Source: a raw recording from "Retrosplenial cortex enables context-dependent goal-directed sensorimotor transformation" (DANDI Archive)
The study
Thirsty head-fixed mice learn to lick for water after a brief single-whisker deflection only while one of two alternating background noises plays; licking after a tone is always rewarded. The authors ask how context changes the flow of cortical activity from sensation to movement.

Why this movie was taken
It is one of many imaging recordings across mice, contexts and trial types, with calcium-insensitive controls, and was not chosen for its content. Awake female mouse PB190 (jRGECO1a; line inferred): widefield left dorsal cortex through cleared skull, no single cells. One grey dF/F panel: brighter means more population calcium, but blood volume and movement also alter brightness. Anterior right, lateral up, midline at bottom; top right is outside the brain. Approximate atlas positions (x, y %): whisker S1 36,42; whisker S2 34,26; whisker M1/M2 70,81; retrosplenial 43,90. Pink noise (whisker unrewarded); whisker deflections at 2.9 and 11.4 s, no-stimulus trial at 21.2 s; no lick responses recorded; other movements unlisted. 0-29.85 s, 0.15 s per frame (15 raw frames averaged); 27.8 µm pixels, enlarged 2x; smoothed, each pixel's 25th percentile subtracted, -2.8 to +6.5%; no haemodynamic, motion or bleaching correction.

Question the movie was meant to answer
Does cortical brightness change around whisker deflections or the no-stimulus trial in this context, where and when, and does it also change at other times?

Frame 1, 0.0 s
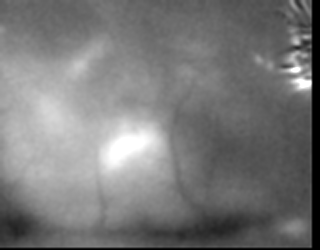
This is the left dorsal cortex of an awake mouse, where jRGECO1a fluoresces more when calcium enters active neurons, so each patch sums many cell bodies and their neuropil. A deflected whisker excites brainstem and thalamic relays, then the barrel field of whisker S1 and whisker S2; these areas project to whisker motor cortex, and frontal areas can help turn sensation into licking. Here pink noise signals that the whisker earns no water, so the experiment asks how far a whisker-evoked signal travels when licking should be withheld.

Nearly 3 s before the first deflection, the cortex is already active and uneven. The strongest signal fills a compact patch medial and slightly anterior to whisker S1, probably hindlimb or trunk somatosensory cortex, while posterior cortex, including probable visual areas, is moderately raised. Whisker S1 and S2 show no comparable focus, and frontal cortex, including whisker motor areas, is nearer its own low baseline. An unlisted limb or postural movement could drive the patch through body feedback, but spontaneous activity is also possible. Dark surface vessels and the dark midline, probably the sagittal sinus, are reminders that blood absorbs light, so slow or broad changes may be partly vascular.

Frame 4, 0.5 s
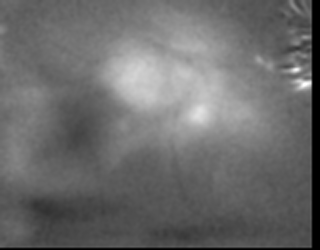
Activity has shifted from medial and posterior cortex to lateral and anterior cortex, more than 2 s before any whisker deflection, so the mouse's own state or behaviour is probably driving it. The probable trunk or hindlimb patch loses much of its signal by 0.2 s and is nearly gone by 0.5 s, while posterior cortex falls more slowly. From 0.3 s two new territories rise together: a broad patch just anterolateral to the whisker S1 point, bordering S2, and a compact focus further forward, close to the atlas position of tongue/jaw S1. Both strengthen by 0.5 s, with a weaker rise around them; the marked whisker motor area shows no clear focus.

Their near-simultaneous onset suggests shared thalamic drive or coupled sensory areas rather than one slow wave. Unlisted whisker, face or jaw movement could provide that drive. The speed and localisation favour neuronal calcium, with its signal fading as calcium is cleared, but uncorrected blood-volume changes may contribute to the posterior dimming.

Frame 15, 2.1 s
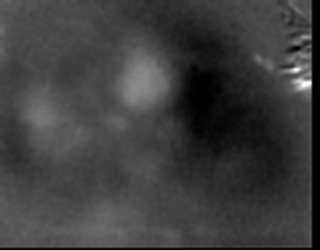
The cortex runs through another spontaneous or behaviour-driven cycle, still before the first whisker deflection. Sensory cortex anterolateral to whisker S1 falls silent by 1.1 s, together with more medial somatosensory cortex, while probable visual cortex and the tongue/jaw sensory-motor band become active. By 1.5 s the rise is broad: the tongue/jaw S1 focus and the trunk or hindlimb patch return, and posterior retrosplenial cortex joins. The anterolateral patch recovers only at 1.8 s, as those regions fade, and is the main one left at 2.1 s.

One territory active while its neighbours are low, then swapping within about a second, resembles the slow alternation of excitation and pauses described in quiet wakefulness; small movements could also drive it. Tongue/jaw cortex drops well below its baseline within 0.3 s, probably through reduced firing plus calcium clearance, perhaps with some haemodynamic darkening. The baseline on which a whisker response must be detected is therefore uneven and changes within a few hundred milliseconds.

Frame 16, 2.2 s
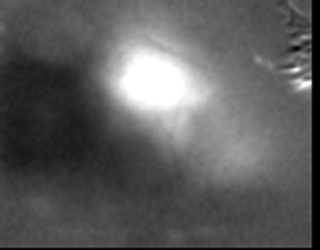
Lateral sensory cortex fires a strong, synchronous burst about 0.65 s before the first whisker deflection, so the stimulus cannot have caused it. The patch anterolateral to whisker S1, already mildly active at 2.1 s, reaches the top of the display range within one 0.15 s frame. Its signal extends into tongue/jaw S1, which reverses from deeply low to about 5% above its baseline. A weaker focus appears farther forward, in frontal cortex anterolateral to the marked whisker motor point, while posterior cortex, including probable visual areas, falls.

The rise is too fast for blood volume, and favours many neurons firing together as pauses end. The main territory is probably face or mouth somatosensory cortex bordering S2, so orofacial movement could supply the drive, with the frontal focus recruited through sensorimotor connections or by a shared motor command. A spontaneous burst would look similar.

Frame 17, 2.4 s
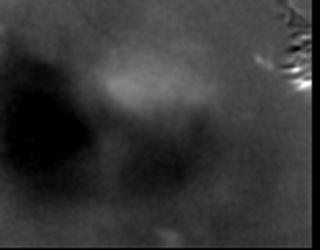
The burst in lateral sensory cortex ends almost as abruptly as it began, and much of the hemisphere becomes quiet about 0.5 s before the first whisker deflection. The probable face or mouth territory falls from the top of the display range to a mild elevation within 0.15 s, and the frontal focus disappears with it. The weak signal that remains lies along the anterior side of whisker S1 and S2; the whisker S1 point itself is at baseline.

Posterior cortex, including probable visual areas, drops to the bottom of the range, and medial somatosensory cortex, probably trunk or hindlimb, forms a second trough. Firing probably stops across these networks, through recruited inhibition or lost thalamic drive, while calcium is cleared. The fall is faster than the roughly 0.4 s half-decay of jRGECO1a measured after visual stimulation (PMC4846379), although the indicator is quicker after brief spike trains. The tissue edge stays steady and different territories fall by very different amounts, so displacement is an unlikely main cause, and blood volume is too slow.

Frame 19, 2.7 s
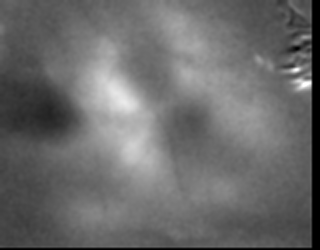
Whisker S1 itself becomes strongly active before its whisker is deflected: this frame ends at about 2.85 s, just short of the 2.9 s stimulus. The peak lies at or slightly lateral to the whisker S1 point and builds over two frames, from baseline at 2.4 s to about 5%. Active cortex forms a band reaching toward S2 and, medially, the probable trunk or hindlimb patch. A fainter rise near the whisker motor point accompanies it, so self-generated whisking with body movement is plausible, though a spontaneous rebound after the pause could look the same.

Other territories keep their own timing. The tongue/jaw band dips at 2.5 s and then rises by 2.7 s, while probable visual cortex briefly recovers before its lateral part falls again. The deflection will thus reach a barrel field already raised, which could mask or mimic an evoked response.

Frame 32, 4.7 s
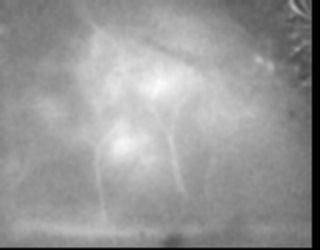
No separate whisker-evoked focus emerges after the 2.9 s deflection. In the frame containing it, whisker S1 is already falling, from about 4.9 to 3.6%, and S2 falls too. Activity moves instead into limb and trunk cortex, with limb cortex rising from about 1 to 4%, and frontal cortex near the whisker motor point strengthens slightly, while face cortex forms a trough. Tissue-edge contrast changes in the same frame, so a body movement probably begins; the deflection may have prompted it, but one trial cannot show that. The high starting level could still mask a brief response. The frontal signal is gone by 3.3 s, while the trunk focus persists.

After this quieting, face and tongue/jaw foci return weakly at 3.6 s. Much of the hemisphere brightens by 4.1 s and further by 4.7 s, when face cortex joins trunk cortex as a strong focus. The pattern suggests movement with arousal. Surface vessels and the midline sinus brighten too, so altered blood absorption or brain displacement probably contributes to the broad rise.

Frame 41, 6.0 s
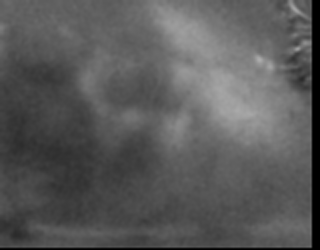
The raised cortical state becomes a sequence of regional bursts and then collapses, with no listed stimulus. Activity moves from the probable face or mouth territory into cortex between whisker S1 and S2 at 4.8 s. By 5.1 s it forms two foci just anterior to those points, perhaps reflecting S1-S2 coupling during whisking or facial movement. The trunk or hindlimb patch fades, becoming a relative trough by 5.4 s. Meanwhile, probable visual cortex builds from a faint focus to the strongest one at 5.6-5.7 s as sensory and tongue/jaw foci decline. Visual input, eye movement or arousal could drive it; spontaneous activity remains possible.

By 6.0 s that focus has vanished, with visual, retrosplenial and trunk cortex just below baseline, leaving relative elevation in the tongue/jaw sensory-motor band. Reduced firing and calcium clearance probably explain the focal loss. The bright vessel contrast fades too, so the hemisphere-wide drop probably includes movement or increased light absorption by blood.

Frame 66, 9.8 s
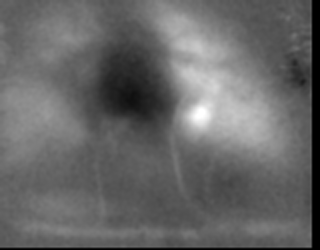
Tongue/jaw cortex fires a train of separate bursts while posterior cortex falls silent, with no listed stimulus. Bursts at 6.2, 6.6, 6.9, 7.2 and 7.7 s lift tongue/jaw S1 to about 4-6%, with near-baseline gaps between the earlier ones, and its motor partner rises in step; weaker repeats continue to 8.9 s. This 2-3 Hz rhythm is near the limit these 0.15 s frames can resolve. Quiet waking can show such delta-range synchrony (PMC6476345), but rhythmic jaw, tongue or limb movement without a recorded lick could drive it too.

Probable visual cortex is meanwhile driven to the bottom of the range by 6.5 s and whisker S1 reaches it at 6.6 s; both recover by 7.2 s. That opposition argues against a uniform blood or motion effect. Face cortex joins strongly at 9.0 s, a visual focus with an arm toward S2 is left at 9.2 s, and by 9.8 s tongue/jaw cortex is active again beside silent face cortex. Vessels also switch from dark to bright by 8.6 s, so blood absorption or brain position probably changes.

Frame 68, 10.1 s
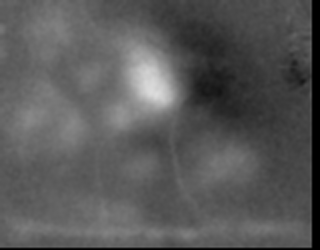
Face or mouth cortex and tongue/jaw cortex trade places within 0.3 s, about 1.3 s before the second deflection. By 9.9 s the tongue/jaw focus has collapsed to a weak remnant, while face cortex is already recovering along the anterior edge of its trough. By 10.1 s that territory bursts as a strong patch anterior to whisker S1 and S2, and the tongue/jaw cortex just ahead of it becomes the new trough. As at 2.2 s, a weaker frontal rise accompanies the burst, anterolateral to the whisker motor point, consistent with sensorimotor coupling or a shared motor command.

Neurons here probably resume firing together after a pause as the tongue/jaw network falls silent; an orofacial movement or spontaneous rebound could each do this. Vessel and sinus brightness changes little, so this local reversal is hard to explain by blood volume. A small focus also appears near the whisker S1 point, so S1 may not stay low until the deflection.

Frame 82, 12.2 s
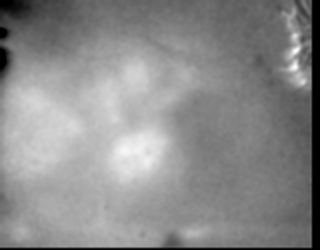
The second deflection arrives during a sensorimotor burst that has already begun. Face bursts recur at 10.4 and 10.7-10.8 s, and by 11.1 s most of the cortex, including whisker S1, is low. In the frame just before 11.4 s, face cortex anterior to whisker S1 and frontal cortex lateral to the whisker motor point rise together, whisker S1 gains about 3.4%, and visual cortex falls. The frontal onset therefore does not need the deflection.

At 11.4 s the peak shifts to a compact focus at the whisker S1 point, which gains a further 1.1%. This remains the best candidate for a thalamic whisker response, and one deflection in another session from this mouse added a similarly placed increment, but changes of this size are ordinary between frames here; self-generated whisking fits equally well.

Limb and trunk cortex rise by 11.6 s and dominate by 11.8 s; at 12.2 s probable visual cortex, now reversed, joins them. Body movement with arousal probably drives this. Tissue-edge contrast, changing from 11.4 s, suggests that displacement adds to the global brightening.

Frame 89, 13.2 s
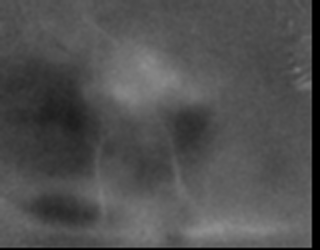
Trunk or hindlimb cortex reaches its strongest burst yet, then the hemisphere falls quiet region by region. The burst exceeds the display range at 12.3-12.4 s, about 1 s after the deflection, so it is too late for a direct whisker response; body movement and its sensory feedback are more likely. It stays strong at 12.6 s, when the tissue-edge contrast has largely faded, so brain displacement alone does not explain it.

Trunk activity has ended by 12.9 s, and face or mouth cortex anterior to S1 and S2 becomes the main focus. At 13.1 s the signal shifts posteriorly toward the whisker S1 point, with no new stimulus, before broadening anteriorly again. Probable visual cortex holds a remnant until then, but drops into a deep trough within 0.15 s, with another in posterior retrosplenial cortex. Synchronous loss of firing and calcium clearance probably explain these local falls; vessels now brighter than tissue suggest that blood or residual motion also shapes the broader dimming.

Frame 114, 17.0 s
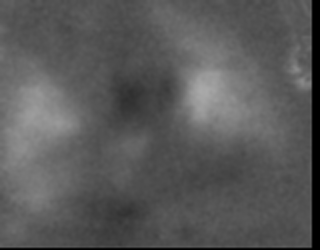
With no listed stimulus, the cortex keeps exchanging activity between opposed territories. A focus at the anterior edge of whisker S1 appears at 13.4 s, about 2 s after the deflection. By 13.7 s firing probably pauses across visual, whisker and tongue/jaw cortex, with face cortex joining the trough by 13.8 s as a medial anterior sensory patch, probably forelimb, becomes active.

The tongue/jaw sensory-motor band then fires in separate bursts at 14.4, 14.9-15.0 and 15.3 s, with pauses or dips between them; jaw, tongue or limb movement without a recorded lick could drive them, but so could spontaneous activity. Visual cortex has meanwhile reversed from trough to elevation. A small focus also appears at the whisker S1 point at 15.0 s. Both unprompted S1 foci weaken the 11.4 s focus as evidence for a whisker response.

By 16.4 s trunk or hindlimb cortex bursts within a broad posterior rise while face cortex is low. Body movement is likely, and bright tissue-edge contrast suggests displacement adds to the signal. By 17.0 s the trunk burst has faded, leaving separate tongue/jaw and visual foci.

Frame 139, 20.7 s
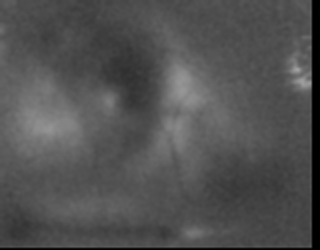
Face and sensory cortex keep cycling between bursts and silence without a listed stimulus. By 17.6 s a compact face or mouth patch, anterior to S2, is active while probable visual and tongue/jaw cortex are low; visual cortex reaches the bottom of the range at 17.7 s. By 18.1 s activity occupies a band from the whisker S1 point into limb cortex, passing to trunk cortex at 18.3 s, then subsides.

At 19.5 s the face territory bursts strongly, with a frontal focus lateral to the whisker motor point. This repeats the pairing at 2.2 and 10.1 s, supporting sensorimotor coupling or a shared orofacial motor command, so frontal brightening alone cannot identify a whisker response. The weaker 17.6 s burst lacked a clear frontal focus. After a tongue/jaw burst at 19.8 s, face and tongue/jaw cortex fire together more strongly at 20.4 s, joined by frontal cortex, and collapse within one frame.

By 20.7 s face cortex is low as visual cortex recovers. A small focus sits at the whisker S1 point at 20.6-20.7 s, about 0.5 s before the no-stimulus trial, further weakening the 11.4 s focus as evidence of an evoked response.

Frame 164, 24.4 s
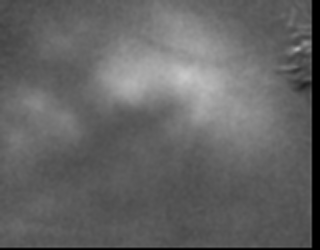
Strong sensory and frontal activity follows the no-stimulus trial at 21.2 s, although no whisker was touched. At 21.3 s activity is modest, mainly in trunk or hindlimb cortex. Within about 0.4 s of the trial, face cortex bursts to about 5%, whisker S1 and S2 rise more weakly, and the frontal focus lateral to the whisker motor point appears. This looks much like what a deflection might be expected to evoke. Probable visual cortex is strong by 21.9 s as frontal cortex falls low.

Face and tongue/jaw cortex fire again at 22.1 s. By 22.5 s a deep trough covers whisker S1 and face and trunk cortex, flanked by visual and compact tongue/jaw foci. Tongue/jaw cortex then fires beyond the display range at 23.1 s, and again with face cortex at 23.6 s; between these bursts, activity appears around whisker S1 and S2. By 23.9 s limb and trunk cortex are raised and face cortex is silent; half a second later face and tongue/jaw cortex form one broad arch. Orofacial movement or rebound firing could cause these bursts. Edge contrast suggests some displacement, but the opposed trunk decrease argues against a uniform artefact.

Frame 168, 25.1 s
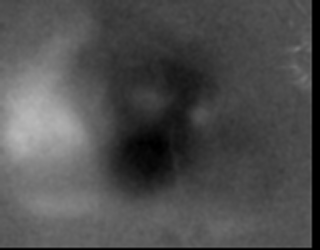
Activity swaps from face and tongue/jaw cortex to posterior cortex, with no stimulus listed nearby. The arch's face portion fades by 24.6 s and its anterior part by 24.8 s, while probable visual cortex strengthens by 24.6 s, then spreads and sends an arm laterally by 25.1 s. Frontal cortex lateral to the whisker motor point also dips by 24.8 s, as it did when visual cortex was strong at 21.9 s.

The deepest silence then develops in probable trunk or hindlimb cortex: a clear trough at 24.9 s deepens to near the bottom of the range at 25.1 s and joins low face cortex. A compact tongue/jaw focus flares at 24.9 s but soon shrinks. This nearly repeats 22.5 s, when visual and tongue/jaw foci flanked a deep somatosensory trough, suggesting a recurring network state. Reduced thalamic drive or recruited inhibition could stop firing while calcium is cleared. Tissue-edge contrast is already weaker by 24.8 s, so returning brain position may contribute, but the opposite posterior change argues against motion alone.

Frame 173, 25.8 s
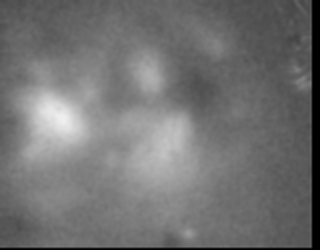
Face cortex bursts, then hands activity on to limb and visual cortex, all within about 0.6 s and more than 4 s after the no-stimulus trial. The trunk or hindlimb trough lifts by 25.2 s, and at 25.4 s the face or mouth territory, anterior to S2, jumps from low to strong as visual cortex fades and a posteromedial trough forms. A frontal focus lateral to the whisker motor point again accompanies the burst through 25.5 s, further supporting a shared orofacial command or sensorimotor coupling.

By 25.6 s both have faded. Limb somatosensory cortex, at the anterior edge of the trunk territory that had dipped again, fires strongly, then the signal spreads medially and posteriorly as it weakens. Probable visual cortex recovers at 25.5 s and is strongest at 25.8 s. A face-then-limb movement could drive this order; rebound after pauses is also possible. Frontal and visual cortex were raised together at 25.5 s, so the opposition suggested earlier is not fixed. Tissue-edge contrast changes little, favouring calcium over displacement.

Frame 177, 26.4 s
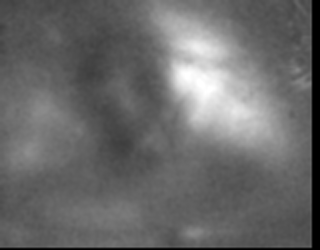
Face cortex and the tongue/jaw sensory-motor band burst in turn, separated by a brief silence, about 5 s after the no-stimulus trial. The face or mouth territory exceeds the display range at 25.9 s, again with a weaker frontal focus lateral to the whisker motor point, while a trough forms medial to whisker S1. By 26.1 s both foci have collapsed, and tongue/jaw cortex is back near baseline as limb cortex fires. That same anterior territory then rises as a broad band at 26.3 s and saturates at 26.4 s, while limb and visual activity fade.

At 24.4 s face and tongue/jaw cortex fired as one arch; here they separate, so they are probably distinct networks that can be coupled. A jaw, tongue or forelimb movement could drive the band, as could rebound firing after the pause. A small focus at the whisker S1 point at 26.1 s, shifting anterolaterally by 26.3 s, again needs no deflection. Stable tissue-edge contrast favours calcium over displacement.

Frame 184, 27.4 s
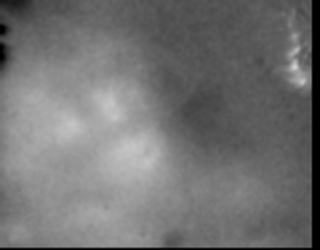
Tongue/jaw activity ends and whisker S1 takes over, nearly 6 s after the no-stimulus trial. The tongue/jaw band peaks beyond the display range at 26.6 s, falls almost to baseline at 26.9 s while face cortex fires, bursts again at 27.0 s, and becomes a relative trough by 27.2 s, probably as firing stops and calcium clears. Whisker S1 rises from 26.9 s and forms a compact focus by 27.0 s, with another in probable visual cortex. A weaker frontal rise just lateral to the whisker motor point follows at 27.2-27.3 s. This S1-then-frontal order is what a relayed whisker response would look like, yet no whisker was deflected, so self-generated whisking or spontaneous activity can probably mimic it.

At 27.3 s tissue-edge contrast changes abruptly, after the S1 onset. Trunk or hindlimb cortex then rises, and much of posterior cortex brightens by 27.4 s, as at 12.2 and 16.4 s. Body movement with arousal is likely, but brain displacement probably inflates the broad rise; the still-low anterior cortex argues against a uniform artefact.

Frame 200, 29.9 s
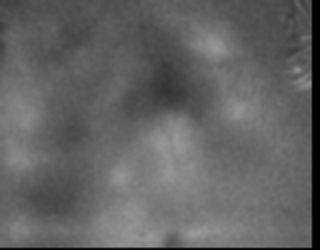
Whisker somatosensory cortex fires strongly near the end of the recording, about 8 s after the no-stimulus trial and without a deflection. The broad posterior rise first subsides toward trunk and visual cortex by 27.9 s, while the tissue-edge artefact weakens. By 28.2 s face cortex and the tongue/jaw band are active together. Both subside by 28.7 s, leaving a trough across limb and trunk cortex.

Face cortex near S2 fires at 29.1 s with the frontal focus lateral to the whisker motor point, then falls quiet at 29.2 s. At 29.4 s a burst centred between whisker S1 and S2, just anterior to S1, reaches the top of the display range; S1 and S2 rise to about 3.5-4%, and a frontal focus lies closer to the whisker motor point. Visual and tongue/jaw cortex form deep troughs beside it. Spontaneous whisking could drive this, as could rebound firing. By 29.9 s the burst has gone and limb cortex is modestly raised.

Neither deflection produced a response clearly separable from this ongoing activity; single trials cannot exclude a small one.

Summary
Calcium entering active neurons raises jRGECO1a fluorescence, so each cortical patch reports summed local activity, including input fibres. In this awake mouse, activity kept jumping among linked sensory, frontal and visual territories, often within 0.15-0.3 s. Probable face or mouth cortex burst at 2.2 s and whisker S1 rose at 2.7 s, both before the first deflection. Limb and trunk activity took over at 2.9 s, and broad brightening peaked near 4.8 s. Tongue/jaw cortex then fired separate bursts 2-3 times per second from 6.2 to 7.7 s, while visual cortex fell silent. A face-frontal burst began just before the second deflection; whisker S1 formed a focus at 11.4 s and trunk cortex dominated by 12.3 s. Further face and tongue/jaw bursts, joint (20.4, 23.6 s) or in turn (25.9-26.6 s), needed no stimulus. Whisker S1 and S2 fired at 29.4 s. Recurrent connections, shared thalamic drive and unlisted movements probably produced these shifts; calcium clearance and inhibition or lost drive could explain troughs. Blood and brain displacement probably contributed to broad changes.

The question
Partly. Brightness changed around both deflections and the no-stimulus trial, but equally strongly at other times. At 2.9 s whisker S1 was already falling. At 11.4 s most of the S1 rise (about 3.4%) and the frontal onset came in the frame before the deflection; the further 1.1% at S1 is the best candidate response, but such steps are ordinary here. Comparable compact S1 foci appeared without deflection at 2.7, 15.0, 20.6 and 27.0 s. Within about 0.4 s of the no-stimulus trial, face cortex burst to about 5% with a frontal focus, as a response might look. Two uncorrected deflections in one context cannot exclude a small response or show a context effect.

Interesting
1. Face bursts repeatedly accompanied a frontal focus (2.2, 10.1, 19.5, 21.5, 25.4, 25.9 s), with no lag at this frame rate. When whisker cortex was the centre (11.4, 29.4 s), the focus lay closer to the whisker motor point. Topographic sensory-to-frontal projections are known (PMC11469677), but an orofacial command is also possible. The pairing is convincing; its cause is uncertain. Face video, the original frame rate and local silencing could test it.

2. Tongue/jaw cortex fired 2-3 bursts per second without recorded licks. In calcium-insensitive control footage from another mouse, the same position showed almost no signal this fast, so it is probably neuronal. Quiet-wake synchrony or small jaw movements could cause it. Confidence is fairly high for the rhythm, low for the cause. Unaveraged frames, jaw video and field-potential recording could decide.

3. Trunk activity accompanied broad brightening and altered tissue-edge contrast at 12.2, 16.4 and 27.4 s, only the first soon after a deflection. Body movement with arousal probably drove it, but displacement may inflate it. Confidence is moderate for the association, low for the cause. Body video, pupil tracking and motion registration could separate these.

